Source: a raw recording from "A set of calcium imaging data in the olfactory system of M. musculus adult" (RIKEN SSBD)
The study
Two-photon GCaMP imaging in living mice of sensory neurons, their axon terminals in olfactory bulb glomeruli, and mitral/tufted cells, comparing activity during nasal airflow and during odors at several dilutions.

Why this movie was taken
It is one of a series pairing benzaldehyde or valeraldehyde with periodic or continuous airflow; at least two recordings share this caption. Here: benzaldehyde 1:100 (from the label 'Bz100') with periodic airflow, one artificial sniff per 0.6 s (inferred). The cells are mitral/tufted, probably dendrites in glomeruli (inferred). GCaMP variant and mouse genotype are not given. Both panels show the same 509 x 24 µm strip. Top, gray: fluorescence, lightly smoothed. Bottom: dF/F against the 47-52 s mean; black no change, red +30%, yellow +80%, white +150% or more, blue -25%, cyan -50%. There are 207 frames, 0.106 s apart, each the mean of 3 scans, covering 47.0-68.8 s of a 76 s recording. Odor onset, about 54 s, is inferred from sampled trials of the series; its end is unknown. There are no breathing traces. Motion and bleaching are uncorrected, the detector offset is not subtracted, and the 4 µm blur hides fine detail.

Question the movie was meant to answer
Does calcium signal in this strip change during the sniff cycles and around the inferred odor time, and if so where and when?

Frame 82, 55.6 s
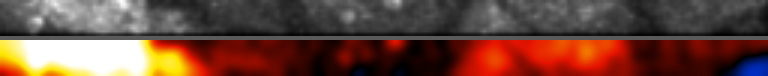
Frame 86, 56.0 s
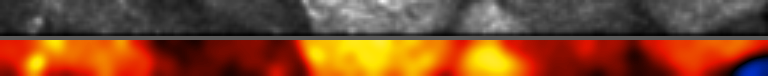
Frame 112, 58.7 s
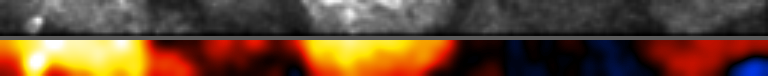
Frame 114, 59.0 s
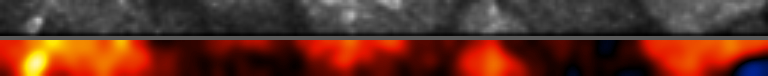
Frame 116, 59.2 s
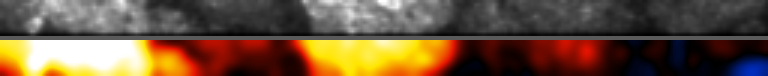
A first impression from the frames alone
The brightest tuft's bursts wax and wane over several sniffs, and the lone post-odor burst may be another crest of this slow cycle. Seen: the notes give strong bursts near 54.9, 56.2, 58.0 and 60.5 s (about +120 to +150%). Weaker bursts (about +80 to +92%) or a skipped cycle fall between them. The isolated +50% burst at 62.2 s comes 1.7 s after the last strong one, so crests are about 1.3, 1.8, 2.5 and 1.7 s apart. The far tuft reaches about the same peak each time, although near the display limit. The weak patch beside the brightest tuft is also highest near the strong bursts (56.3, 58.1 and 60.7 s) and low at 55.6 and 59.2 s. Inference: a slow excitability or inhibition cycle, restarted by odor onset and outlasting it, could explain the skipped sniff, the uneven bursts and the late burst together. The notes treat these as separate events. Main alternative: a 0.6 s sniff is about 5.7 frames, so sampling phase repeats every three sniffs and could mimic part of the pattern. The intervals are not all three sniffs, and a 40-point difference seems large for that.

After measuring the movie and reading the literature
One glomerulus answers odor sniffs unevenly but repeatably
When benzaldehyde is given in regular sniffs, one spot in a living mouse's olfactory bulb answers the first sniff, skips the second, answers strongly again at the third and sixth, and repeats this order in all three trials examined, while a neighbouring spot answers every sniff about equally.

First, what could not be tested: unaveraged scans, other sniff intervals and the sensory input to this glomerulus were unavailable, so cause and mechanism are open. The test for a slow rhythm continuing after odor came out negative (p 0.48 and 0.19).

What is seen is a striking, repeatable unevenness. With one benzaldehyde sniff per 0.6 s, the far tuft answers all ten sniffs almost equally. The brightest tuft answers sniff 1 strongly, skips sniff 2, answers sniff 3 strongly, fades, rises again at sniff 6 and climbs once more through sniffs 9-10. The skip and the crests at 3 and 6 occur in 3 of 3 benzaldehyde movies. Even without onset and final sniffs, the orders correlate 0.91-0.98 between movies. Odor onset is 0.555 s later in movie 146, and alignment by odor sniff gives 0.98 where a one-sniff shift gives negative values. The order thus belongs to the odor response, not to recording time.

The projection is not to blame. Averaging three scans per frame could change peaks by at most 17% in the worst simulated case and sniff means by 5%; the measured peak range is 43-53%. Unsaturated parts of the tuft agree.

Several measurements speak against a regular cycle. Sniff 9 is not a separate crest in any of three movies, so only one clean interval is seen. Early windows shift a crest by one sniff. Valeraldehyde lacks the pattern in 2 of 2 periodic movies, but the single continuous one shows small crests at sniffs 2 and 5. I therefore withdraw 'every third sniff'.

The late burst is not alone. In 2 of 2 periodic benzaldehyde movies it follows a silent sniff and opens a decaying sniff-locked train. Valeraldehyde also leaves a short train, so leftover odor may contribute. With continuous airflow one small bump remains in this tuft (+0.18, at most 0.05 before odor), though the far tuft reached 0.21 on the same statistic before odor; this is one event in one movie. The weak patch follows the bright tuft, but light spread may explain it.

The best reading is a process longer than one sniff: strong onset, a skipped sniff, recovery and a second wave. Separate transients explain much of it; a true oscillation is possible (20%). The nearest paper opened, PMC8059884, reports nonlinear changes over successive inhalations and close matching of input and output. What remains new is this sniff order in one glomerulus. The source paper could not be opened and may plot it.

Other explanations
1. Separate transients (about 45%): onset inhibition or depolarization block removes sniff 2, then recovery and adaptation, with an offset effect at the end, without a cycle. For: largest effects at onset and offset, no crest at sniff 9, no post-odor rhythm. Against: the sniff 6 wave, 3 of 3 movies.
2. Patterned sensory or local excitatory input (open, about 35%, compatible with any of these): PMC8059884 found glomerular glutamate and mitral/tufted calcium closely matched.
3. Frame-sampling alias (below 2%): worst simulated case 5% for sniff means and 17% for peaks, against 43-53% measured in peaks of sniffs 4-9; the order survives the changed onset in 146.
4. Saturation, motion, focus, bleaching (below 3%): blocks with no saturation agree; neighbours in the same frames differ.
5. Uneven odor delivery (about 5%): the far tuft is steady and the right-hand region declines smoothly; a threshold effect in this receptor is not wholly excluded.
6. Post-odor train from leftover odor (about 40%): valeraldehyde also leaves a short decaying train (0.58, 0.40, 0.14 in 150). Against it as the sole cause: the silent sniff before the benzaldehyde train and the single bump in 144.

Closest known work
Nearest opened: PMC8059884 (passages read). Same: in mouse mitral/tufted glomeruli, successive inhalations give nonlinear adapting, facilitating or suppressive changes, varying with odor, and calcium follows glutamate. Differs: change is summarised as first against second-to-last inhalation; passages read show no skipped second sniff followed by a second wave. Left as new: this particular reproducible sniff order in one glomerulus.
Others: PMC3610170 (passages read), mitral/tufted calcium predicted by one sniff-triggered shape with habituation. PMC3027679 (passages read), artificial nasal airflow in rats, no such pattern in passages matched. PMC11908152 (passages read), suppression grows with excitation; no sniff-by-sniff sequence in passages read. PMC5890244 (passages read), first sniff only. PMC4254087 (abstract only), mitral bursts over 100 s. PMC6597857 and PMC4672005, abstracts only.

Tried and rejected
- Alias of 0.106 s frames or averaging: too small. Coarser two-frame binning keeps the skip at sniff 2, the highs at sniffs 6 and 10 and the lows at 5 and 8; in 146 it moves the early high to sniff 4.
- Order fixed to recording time: rejected.
- Clipping: rejected.
- Parts of the tuft alternating: rejected.
- 'Every third sniff' as a rule: withdrawn, no separate crest at sniff 9 in 0 of 3 movies supports it.
- Slow rhythm continuing after odor: not supported.
- 'Lone' burst: rejected.
- My earlier dismissal of the weak patch: corrected; it tracks the bright tuft, independence undecided.

